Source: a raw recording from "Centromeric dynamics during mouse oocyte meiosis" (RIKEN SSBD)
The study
The collection holds confocal time-lapses of mouse oocytes in meiosis, made to follow SUMO, PIAS ligases, Sgo2 and PP2A at centromeres, and centromeric cohesion. Sgo2 (shugoshin 2) is known as a protector of centromeric cohesion.

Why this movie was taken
It is one of several similar recordings of oocytes expressing Sgo2-SunTag; no other treatment is stated. Left panel: fluorescence, Sgo2-SunTag in green and H2B-mCherry (chromosomes) in magenta, a maximum projection of 10 planes 2.5 µm apart. Right panel: transmitted light, middle plane only. Field 30 µm, 0.085 µm per pixel. 141 frames about 2.1 min apart, 0 to 293.9 min; 7 are missing and black. The stage at the first frame is not recorded. Depth is lost in the projection, so chromosomes can overlap. Whole-field jumps are probably the microscope re-centring. Images are smoothed, gamma 0.8, with one fixed contrast per channel; weak green may be mostly background, and bleaching is uncorrected. SunTag is usually read through a fluorescent antibody fragment, so diffuse green need not be Sgo2.
Question the movie was meant to answer (inferred): where is the Sgo2-SunTag signal relative to the chromosomes, and do its position and strength change over time as the chromosomes move?

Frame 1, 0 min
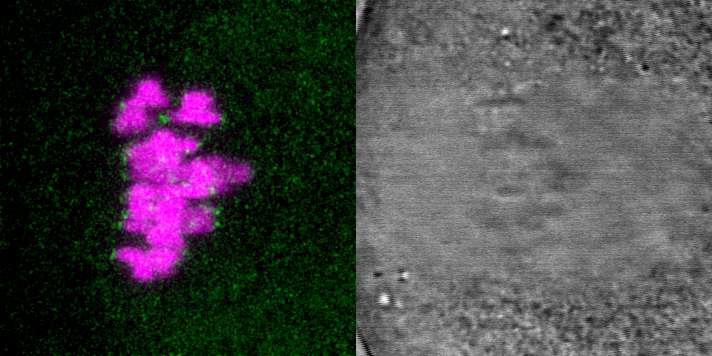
This mouse oocyte is probably in late prometaphase or metaphase of meiosis I, with its chromosomes gathered across a spindle but not yet separated. H2B-mCherry shows thick, partly overlapping chromosome masses in a rough plate about 17 µm long, with one mass protruding from it. The smooth, granule-poor zone around them in transmitted light fits a spindle that excludes organelles, lying across the plate and close to the cortex.

In meiosis I, each bivalent joins two homologous chromosomes through crossovers and cohesion along the arms. Separase cuts arm cohesin at anaphase I, letting homologues part, while shugoshin 2 is known to recruit PP2A, which keeps cohesin's Rec8 subunit dephosphorylated and resistant at centromeres. Sister chromatids therefore stay paired until meiosis II.

Sgo2-SunTag forms small, weak foci, many at the outer margins on both sides of the plate. Mouse centromeres lie near chromosome ends, so this is where they should sit if spindle fibres are pulling homologous centromeres toward opposite poles; the projection cannot pair individual foci. The diffuse cytoplasmic signal may be unbound reporter. The movie can now test whether the foci stay with the centromeres, and at what strength, if the chromosomes separate.

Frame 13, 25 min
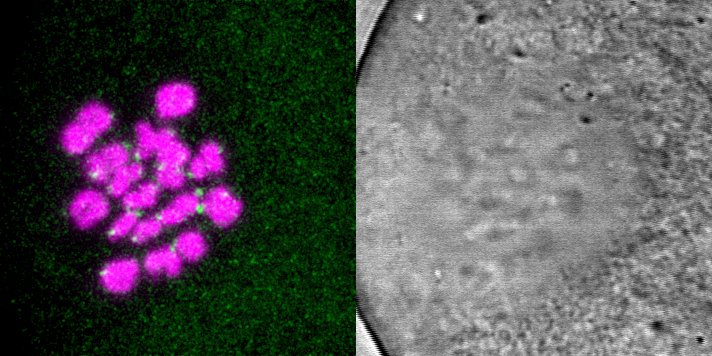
The oocyte still has not divided its chromosomes: they have spread from a compact plate into a wider array, without forming two departing groups. From 4 to 21 min, several elongated H2B-mCherry bodies, probably bivalents stretched between the poles, lie nearly parallel and gradually slant together. By 25 min the array is roughly 15 by 18 µm, with many rounder, well-spaced bodies. The organelle-poor zone also looks rounder. The whole spindle is therefore probably turning, so that the plate is seen more face-on and bivalents more end-on. Loosening of the plate, or homologues starting to part, could also contribute; the projection cannot exclude either.

Sgo2-SunTag foci remain attached to chromosomes, including bright ones at the tips of outer bodies at 21 min. By 25 min many lie inside the array, between neighbouring bodies, as expected if pole-facing centromeres are now viewed along the spindle. Their brightness fluctuates, with no clear sustained loss or gain.

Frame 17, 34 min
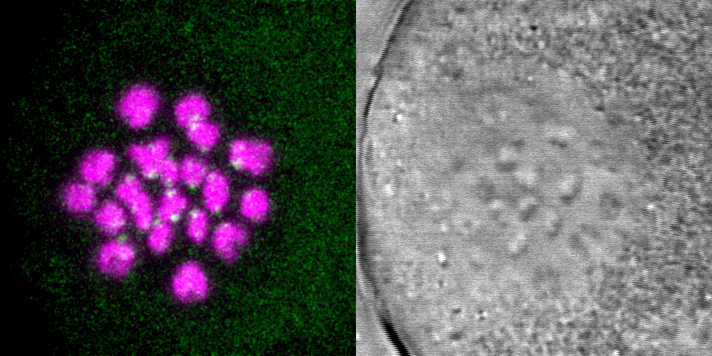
The spindle has probably finished tipping, so its chromosome plate now faces us, and the whole array is turning about an axis close to our line of sight. From 25 to 34 min the outer chromosomes keep their order while circling the same way by roughly 35°. The nearby cortex stays where it was, so the spindle is rotating within the oocyte rather than the oocyte rolling. Cytoplasmic flow or forces on the spindle could drive this.

Seen face-on, the chromosomes resolve into about 20 bodies, with larger ones around a core of mostly smaller ones. Many also appear in the single transmitted-light plane, as a plate lying in focus would. Twenty matches the mouse's unseparated bivalents and makes homologue parting at 25 min less likely, though 20 metaphase II chromosomes would give the same count.

Sgo2-SunTag foci still lie on or beside the chromosomes, many now overlying their bodies, as expected for pole-facing centromeres seen end-on. Their brightness flickers without a clear trend.

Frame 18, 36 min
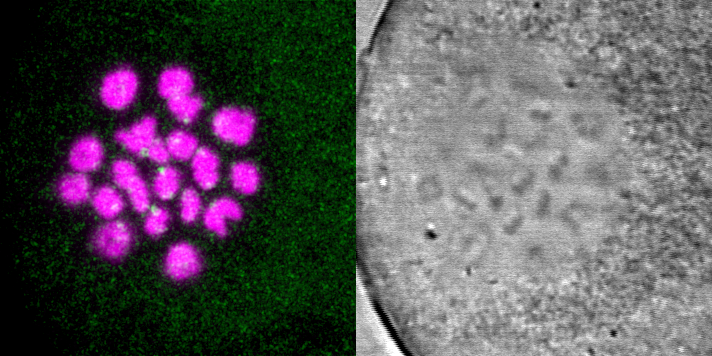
The spindle still holds its chromosomes in one unseparated array, and the plate keeps turning slightly in our plane of view. Relative to one another, the outer chromosomes circle about 5° in 2 min, in the same order, with no groups parting and no chromosome lost. The accompanying shift of the whole array resembles that of the cortex, so it is mostly re-centring.

Depth has probably changed too. The chromosomes now show as sharp, dark rods and rings in the single transmitted-light plane, one outer H2B-mCherry body has dimmed, and its neighbour across the array shows a clear horseshoe. That body may be a bivalent looped around its crossovers, but a bent pair of sister chromatids would look similar.

Fewer Sgo2-SunTag foci are visible. The survivors sit at chromosome ends, several facing the core. Such small foci can fall between planes 2.5 µm apart, so this dip, and probably some of the earlier flicker, need not mean Sgo2 left the centromeres.

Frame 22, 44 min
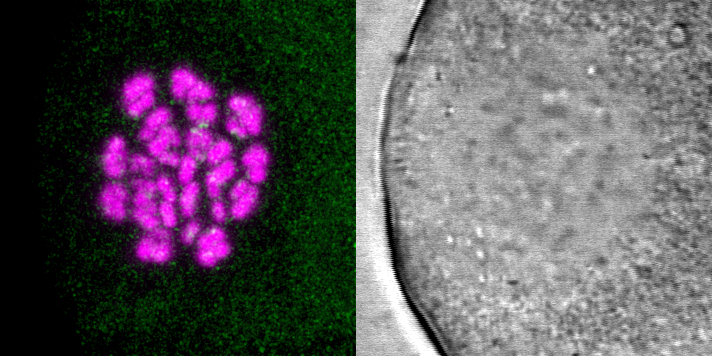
The oocyte has probably just entered anaphase I, with homologues starting to part between 42 and 44 min. Until 42 min the bodies keep their order while the array narrows slightly. Then, in one 2-min step, many H2B-mCherry bodies become grooved or doubled, and smaller, dimmer pieces fill the gaps throughout the array. Separase cutting arm cohesin would release the bivalents this abruptly. Because the plate faces us, the two sets should move mainly along our line of sight, so they overlap in projection instead of forming two visible groups. A sudden tilt or movement during the scan remains possible, and metaphase II sister separation is less likely because mouse eggs normally arrest there.

The count of about 20 beforehand, now clearly more, strengthens the view that these were bivalents.

Sgo2-SunTag foci persist but remain sparse: some mark chromosome ends at 42 min, and a small cluster sits between inner chromosomes at 44 min. Any loss or retention at centromeres cannot yet be judged.

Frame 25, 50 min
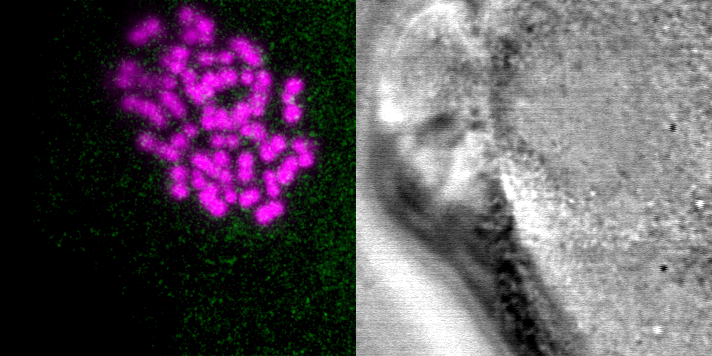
The oocyte is advancing through anaphase I, and its nearby cortex has begun to deform strongly, probably at the start of polar body extrusion. Between 44 and 50 min the larger H2B-mCherry bodies resolve into many small, often two-lobed ones, clearly more than the earlier 20. This fits homologues parting while sister chromatids, arms released, stay joined at their centromeres. The array lengthens only modestly, to about 19 µm, and no two clean groups appear, consistent with sets separating largely in depth. Some bodies nearest the protrusion have dimmed, perhaps by moving toward the edge of the imaged depth.

The cortex, smooth at 46 min, buckles at 48 min and bulges by 50 min beside the array. Actomyosin contraction could drive this, though a temporary bleb or a refocus remains possible.

Sgo2-SunTag leaves the chromosomes within minutes of anaphase onset: about 25 to 30 distinct foci at 31-40 min become 16 at 42 and 44, 7 at 46 and almost none from 48. Detection was steady for the previous 40 min, so bleaching or foci slipping between planes can hardly explain so abrupt a fall. In other work, Sgo2 disappears from mouse oocyte centromeres in late anaphase I [PMC12436617]; the reporter seems to go earlier here. Paired sisters therefore need not imply continuing protection after separase acts.

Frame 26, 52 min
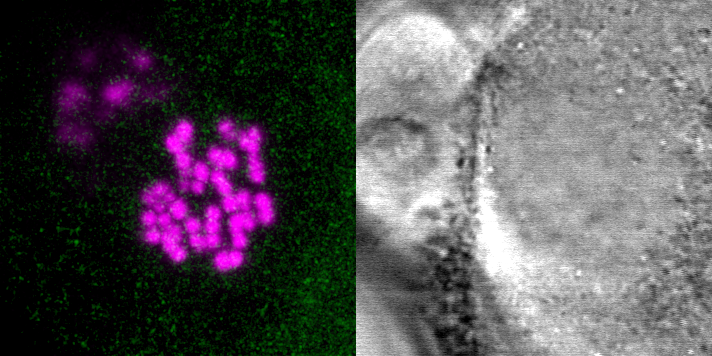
The oocyte has now pulled its homologues into two sets, which makes anaphase I much more secure. H2B-mCherry shows a bright set about 11 by 13 µm within the organelle-poor cytoplasm, and a dim set centred roughly 12 µm away, over the cortical bulge. The dim set probably lies near the edge of the imaged depth, so its faintness need not mean less chromatin. This is an abrupt step for 2 min. Spindle elongation probably drives it, perhaps with the spindle axis tilting so that a separation already under way in depth becomes visible.

The oocyte is probably retaining the bright set and sending the other into a forming first polar body. The boundary beside the bulge has straightened, but a completed furrow cannot be recognised.

Many retained bodies still look two-lobed, as expected for sister pairs. No Sgo2-SunTag foci stand out on either set, so if sisters remain joined, they do so without a detectable Sgo2 focus here.

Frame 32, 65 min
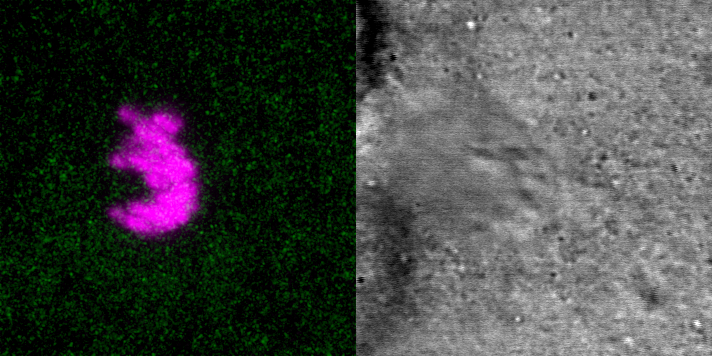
The oocyte is probably in late anaphase or early telophase I, gathering its retained chromosomes into one cluster. Between 55 and 61 min the gaps between H2B-mCherry bodies close progressively, while neighbours keep much of their arrangement. By 65 min individual sister pairs merge into a curved mass about 8 by 11 µm, narrowed mainly along one axis. Real clustering near the spindle pole probably contributes, but the set also seems to tip toward edge-on, which would stack its chromosomes in projection.

The open side of the curve faces a tapered organelle-poor zone leading toward the nearby cortex. That zone is probably the anaphase spindle, now lying nearer our plane of view, with outer chromosome arms trailing into it.

The sibling set disappears by 55 min as the focal plane changes, so it probably left the imaged depth; polar body closure remains unseen. No Sgo2-SunTag foci rise above background specks, extending their apparent absence through late segregation.

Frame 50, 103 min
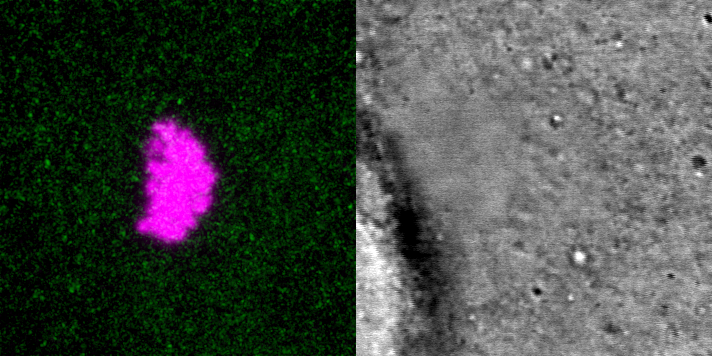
The retained chromosomes complete their anaphase I clustering, then probably begin the transition to meiosis II. Between 65 and 84 min the arms trailing toward the cortex are drawn into the mass, closing the open curve. By 90 min H2B-mCherry forms a compact band about 5 by 10 µm. Transmitted light shows parallel streaks within the set at 71 and 78 min, consistent with arms aligned along the spindle; shortening arms and closer packing near the pole probably drive the change. The smooth zone persists between chromosomes and cortex, probably holding the remaining central spindle.

By 97 to 103 min the mass becomes knobbier and widens to nearly 7 µm. This may be early loosening as a second spindle assembles, though slight turning could do the same. It does not swell into a nucleus, as expected in mouse oocytes, which normally pass directly into meiosis II.

No Sgo2-SunTag foci rise above background, so no return to centromeres is detectable yet. The sibling set and polar body closure remain unseen.

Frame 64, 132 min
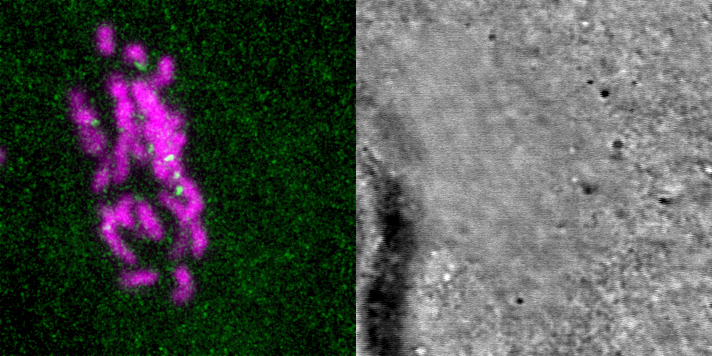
The oocyte is probably assembling its second meiotic spindle and entering prometaphase II without a visible nucleus. The H2B-mCherry mass stays compact until 107 min, becomes lobed by 113 min, then opens into separate rods. The array lengthens from about 13 to 24 µm between 122 and 132 min, with many rods along its axis. The organelle-poor zone enlarges too, so growing microtubules are probably pulling and pushing chromosomes along a spindle lying roughly parallel to the cortex, although some turning could contribute.

Sgo2-SunTag returns to the chromosomes: faint specks by 128 min become distinct foci at 132 min. One lies midway along a long body, as expected if a sister pair is held at its centromeres with its arms splayed, though this pairing is unresolved. Bleaching alone cannot explain the earlier absence; in other work, Sgo2 also leaves mouse oocyte centromeres in late anaphase I and reaccumulates strongly in meiosis II [PMC12436617]. In meiosis I, Mps1 activity is needed for the centromeric, protective pool, while Bub1-dependent histone H2A phosphorylation recruits a pericentromeric one [PMC5612927]. Rising CDK1 and kinetochore kinase activity may restore similar recruitment here. Renewed binding does not itself demonstrate cohesin protection.

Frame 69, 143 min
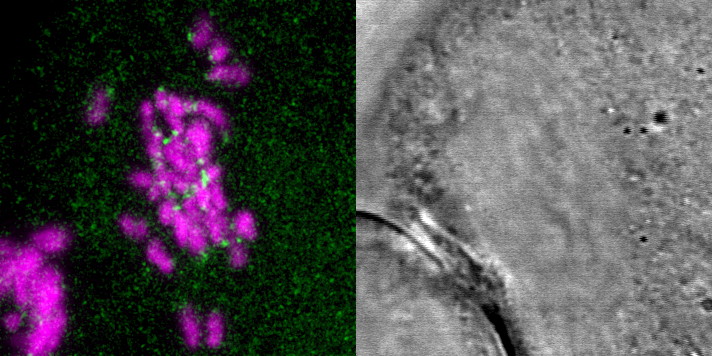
The oocyte is in prometaphase II, with most chromosomes moving toward the middle of the spindle while a few stay near its ends. Between 132 and 143 min, the loose rods gather into a core about 15 µm long. Three bodies at one end, a pair at the other and a single rod beside the core stay outside, stretching the full array to roughly 28 µm. Gaps open between core and outliers, so tilt alone is an unlikely explanation. Motors and attachments to both poles probably centre the core, while the outliers may lack a correct attachment.

Sgo2-SunTag stays on the chromosomes. It marks the tips of outlying bodies at 139 and 141 min, where mouse centromeres should be, and by 143 min forms numerous foci within the core. Distinct foci roughly double in number between 132 and 143 min, which suggests continued loading.

The sibling chromosome set returns to view as a clump inside a rounded body with its own boundary, which is strong evidence for the first polar body. It carries only scattered, mostly weak Sgo2-SunTag specks, without the bright foci of the oocyte's core. Complete abscission remains unproven.

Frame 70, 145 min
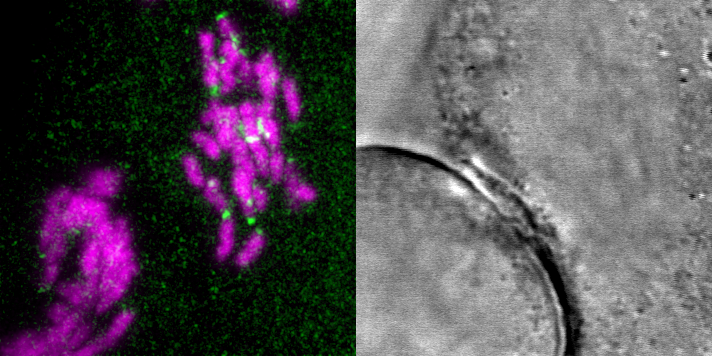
The oocyte continues chromosome congression in prometaphase II, and the outlying pair at one spindle end has probably moved about 2 to 3 µm toward the core in 2 min, after allowing for the field shift shared with the cortex. Bright Sgo2-SunTag foci sit at or beside the core-facing ends of this pair. If those foci belong to the outliers, their centromeres are leading and their arms trailing, as expected when kinetochore motors or microtubule pulling carry them inward. One bright focus also lies near a core chromosome's tip, so its ownership is uncertain.

The core has not tightened: its rods look more separate and more nearly parallel to the spindle. Real loosening or a change in imaged depth could explain this. A bright Sgo2-SunTag cluster persists within the core, supporting stable loading. The opposite outliers lie mostly outside the field, so their congression cannot be judged.

The first polar body's chromosomes now resolve partly into rods, still without distinct Sgo2-SunTag foci.

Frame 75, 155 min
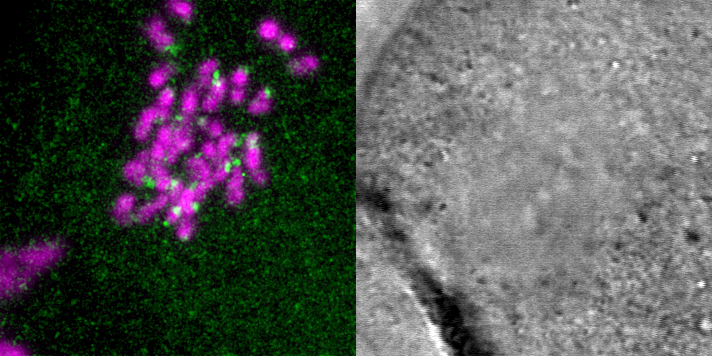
The oocyte continues prometaphase II congression: the outlying pair reaches the core at 147 min, and no gap sets it apart by 149 min. The core then becomes less spindle-like, changing from about 11 by 21 µm to 13 by 15 µm by 155 min, with many H2B-mCherry rods looking shorter and rounder. Chromosomes moving toward the spindle equator probably contribute, but the organelle-poor zone also looks rounder, so the spindle may be tipping toward our line of sight.

Congression remains incomplete. At the opposite end, back in view as the field shifts, a trio is still separated from the core by several micrometres, and another short file of bodies trails behind it. These may be awaiting stable attachment to both poles.

Sgo2-SunTag keeps loading: its brightest foci now stand about 60% further above background than at 132-143 min, at chromosome tips and between neighbouring bodies, including a core-facing focus on one outlier. The trio shows no distinct focus, so detection is uneven. The polar body's chromosomes carry at most weak specks before they mostly leave the field, and its diffuse signal is only about a third of that in the oocyte's cytoplasm, so less reporter is available there.

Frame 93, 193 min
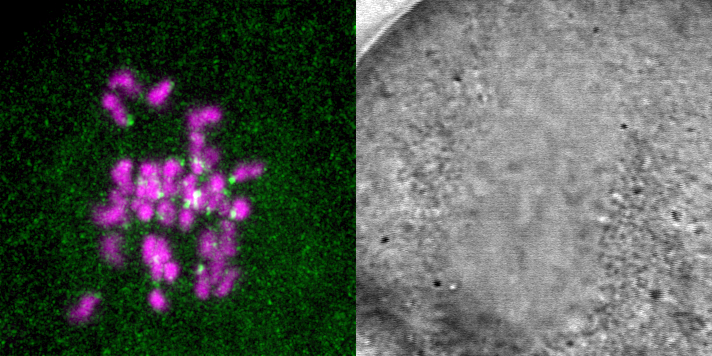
The oocyte remains in prometaphase II: chromosomes repeatedly gather near the spindle's middle, but no stable plate holds. A gap crosses the array at 162 min and is gone by 168. Rods form a dense core about 10 by 12 µm at 181 min, disperse again by 187, then form a band about 6 µm thick at 193, with bodies still beyond both sides. The organelle-poor zone is clearly elongated by the end, so any earlier tipping did not last.

Many sister pairs have probably come apart. Some 30 or more bodies can be distinguished, and those lying free each carry about 3% of the visible H2B-mCherry, less than half the share of a free bivalent in meiosis I and about half that of free bodies in a similar oocyte in meiosis II. That is near the 2.5% expected of one chromatid among 40, rather than the 5% of a sister pair; projection and small chromosomes limit the estimate. Single chromatids cannot normally attach stably to both poles. Oocytes without Sgo2 lose sister cohesion at anaphase I and cannot build tension in meiosis II [PMC5612927], but this oocyte does carry the reporter, so its cause is open.

Sgo2-SunTag foci persist at chromosome tips, near their brightest until about 185 min. At 181 min, one joins two outlying rods in a V, suggesting that some sisters are still held at centromeres, though adjacent chromosomes could look alike. Many other rods carry a focus at a single tip.

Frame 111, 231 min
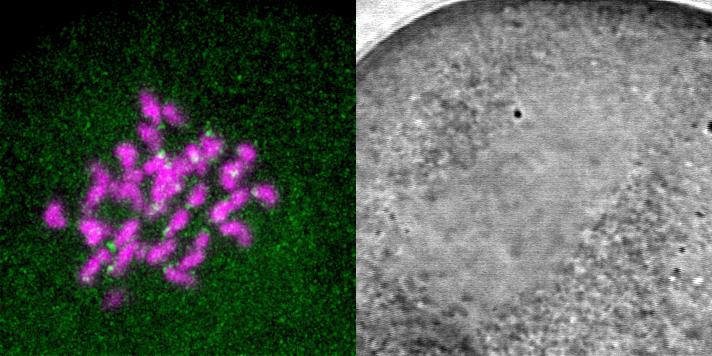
The oocyte remains in prometaphase II, and its chromosomes still fail to settle into a plate. The band seen at 193 min breaks up by 199. H2B-mCherry bodies then rearrange throughout the spindle, and by 231 min they occupy a loose array about 20 by 19 µm, with single bodies still outside it. Free bodies keep the small, single-chromatid-like share of H2B-mCherry, so early sister separation probably underlies the dispersal, with slow error correction or weak spindle organisation as possible contributors.

The spindle has probably also turned by some 40° in our view. From 212 min onward, the organelle-poor zone and many rods slant along a shared new axis. A smooth cortex cannot show whether the whole oocyte rolled with it.

Sgo2-SunTag foci persist at chromosome tips but are fading. Single frames flicker, as between 225 and 231 min, yet averaged over 210-230 min the brightest foci stand about 30% less above background than at 150-190 min. The diffuse signal rises meanwhile and H2B-mCherry does not dim, so general loss of imaging brightness is an unlikely cause. Sgo2 may be leaving centromeres slowly; bleaching of a stably bound pool, or dilution of label by newly made reporter, could do the same. Some foci sit where two rods meet end to end, as at 199 and 218 min, which fits a few sisters still joined, although neighbours could meet by chance.

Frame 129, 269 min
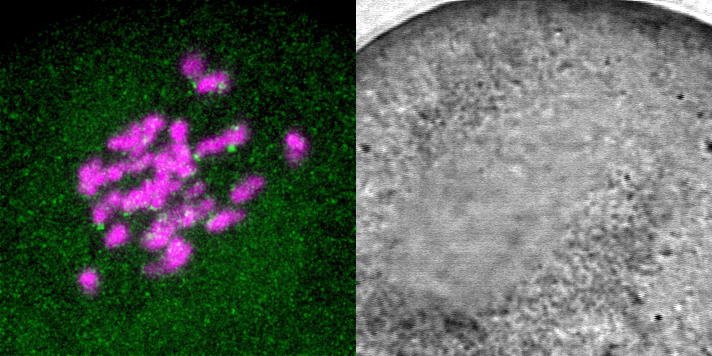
The oocyte is still in prometaphase II after more than two hours, with a spindle that pulls its chromosomes into line but does not hold them at the middle. At 237 and 244 min several H2B-mCherry bodies lie far out toward the spindle ends. By 250 min many rods run parallel to the long organelle-poor zone, and by 256 they gather into a core with files and single bodies still beyond it. At 269 min the core remains about 15 by 13 µm, with outliers on several sides and no two separating sets. Microtubules therefore probably engage most chromosomes, while attachments keep failing, as expected if many bodies are single chromatids without a sister to pull against. Slow maturation or light damage could contribute.

Sgo2-SunTag continues to weaken on the chromosomes. Foci still number about two dozen, but by 250-270 min the brightest stand less than half as far above background as at 150-190 min, while the diffuse signal keeps rising. Gradual release, bleaching of bound tag or changing label supply could each explain this. At 256 min foci mark the core-facing tips of some outliers, suggesting centromeres lead and arms trail poleward, although these chromosomes cannot be followed individually.

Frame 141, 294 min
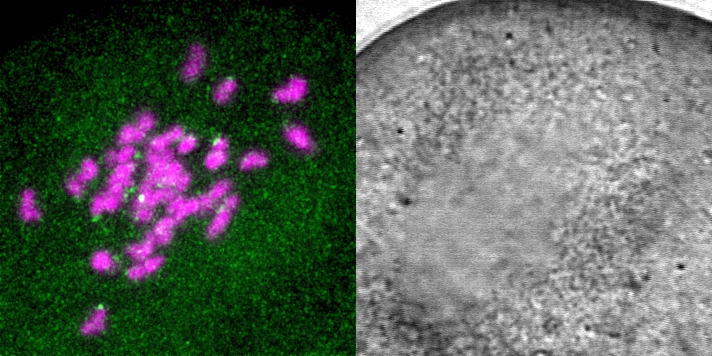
The oocyte ends the movie in prometaphase II, having gathered most chromosomes into a plate once more without keeping them there. At 273 and 277 min H2B-mCherry bodies are scattered along the spindle. By 281 min most form a band about 7 µm thick, lying across the spindle's long axis. It widens by 290 min and loosens by 294, when the whole array spans about 26 µm. Several bodies stay near both spindle ends throughout, so alignment is partial even at its best. The spindle can therefore still move chromosomes inward, but their attachments probably do not become stable. Free outliers look like single rods and carry about 3% of the H2B-mCherry each, so many are probably lone chromatids; what separated them is unresolved.

Sgo2-SunTag foci persist on chromosomes at about half their peak brightness, no longer clearly falling. One outlier at 294 min carries its focus at the core-facing tip, but another at 281 min has it on the outward side, so centromeres do not always lead. Detectable foci thus vanish within minutes of anaphase I onset, return in prometaphase II, peak near 155-185 min and last, dimmer, to the end. If these rods are single chromatids, Sgo2 can remain on them where sister cohesion has gone, so its presence does not prove protection.

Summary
This mouse oocyte separates homologues in meiosis I, then builds a second spindle without an intervening nucleus. From 0 to 42 min, about 20 chromosome bodies, probably bivalents, remain unseparated while the spindle appears to tip and turn. At 42-44 min they abruptly resolve into more pieces, consistent with separase cutting arm cohesin. By 52 min two sets are visible. The cortex bulges, and the sibling set later reappears inside a rounded body, probably the first polar body; abscission is unproven.

The retained chromosomes cluster by 90 min, loosen from about 97-113 min and spread along an elongating spindle by 132 min. They then gather and disperse repeatedly until 294 min without holding a stable plate, probably because many sister pairs have already come apart. Sgo2-SunTag sits on chromosomes early, is lost within minutes of anaphase I onset, returns by 128-132 min, peaks near 155-185 min and then fades by about half. Sgo2 is known to bring PP2A to centromeres and protect cohesin there, but this movie shows neither PP2A nor cohesin.

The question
The movie largely answers this. Sgo2-SunTag foci lie at chromosome margins or tips, where mouse centromeres should be: at both plate margins at 0 min, and at rod tips or between neighbouring bodies at 155 and 294 min. No centromere marker confirms this, and projection can make foci overlap chromosomes by chance.

Signal strength changes in three ways. First, about 25 distinct foci at 36-40 min fall to 16 at 42-44, 7 at 46 and almost none from 48 min. Three similar oocytes lose their foci over a few frames at the same stage, so this is a regular release, and the later return rules out bleaching alone. In other work, Sgo2 leaves mouse oocyte centromeres in late anaphase I and reaccumulates in meiosis II [PMC12436617]. Second, foci return at 128-132 min and brighten until about 155 min, beyond their meiosis I level. Third, the brightest foci then lose about half their height above background by 250-294 min, while the diffuse signal rises and H2B-mCherry does not dim. Two similar oocytes show a smaller decline. Slow Sgo2 release, bleaching of bound tag or changing label supply could cause it.

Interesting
1. The second spindle gathers chromosomes repeatedly, as at 193 and 281 min, but does not keep them aligned, whereas two similar oocytes form compact plates before their recordings end. Free bodies here each carry about 3% of the H2B-mCherry, near the 2.5% of one chromatid, against about 6% in one of those oocytes. Early sister separation is therefore the likely reason, with moderate confidence, since projection and small chromosomes affect the estimate. Why sisters part is open: weak protection, reporter expression or light damage are candidates. Chromosome spreads with centromere and Rec8 staining, plus low-light and reporter-free controls, would test this.

2. Some outlying single rods carry one Sgo2-SunTag focus at a tip, as at 294 min. If these are separated chromatids, as their H2B content suggests, Sgo2 can persist where cohesion has gone. This fits reports that Sgo2 and PP2A at metaphase II centromeres do not confer efficient protection [PMC12436617]. My confidence is moderate, because individual small sister pairs could look like one rod. The same spreads, stained for Sgo2, would decide.

3. The polar body's chromosomes show only weak specks at 143-155 min, while the oocyte's carry bright foci; a similar oocyte shows the same contrast. The polar body's diffuse signal is about a third of the oocyte's, so low reporter supply may explain part of it; weak CDK1 or Bub1 activity there is another possibility. My confidence is moderate for the difference, low for the cause. Staining both for endogenous Sgo2, Bub1 and phosphorylated H2A would help.

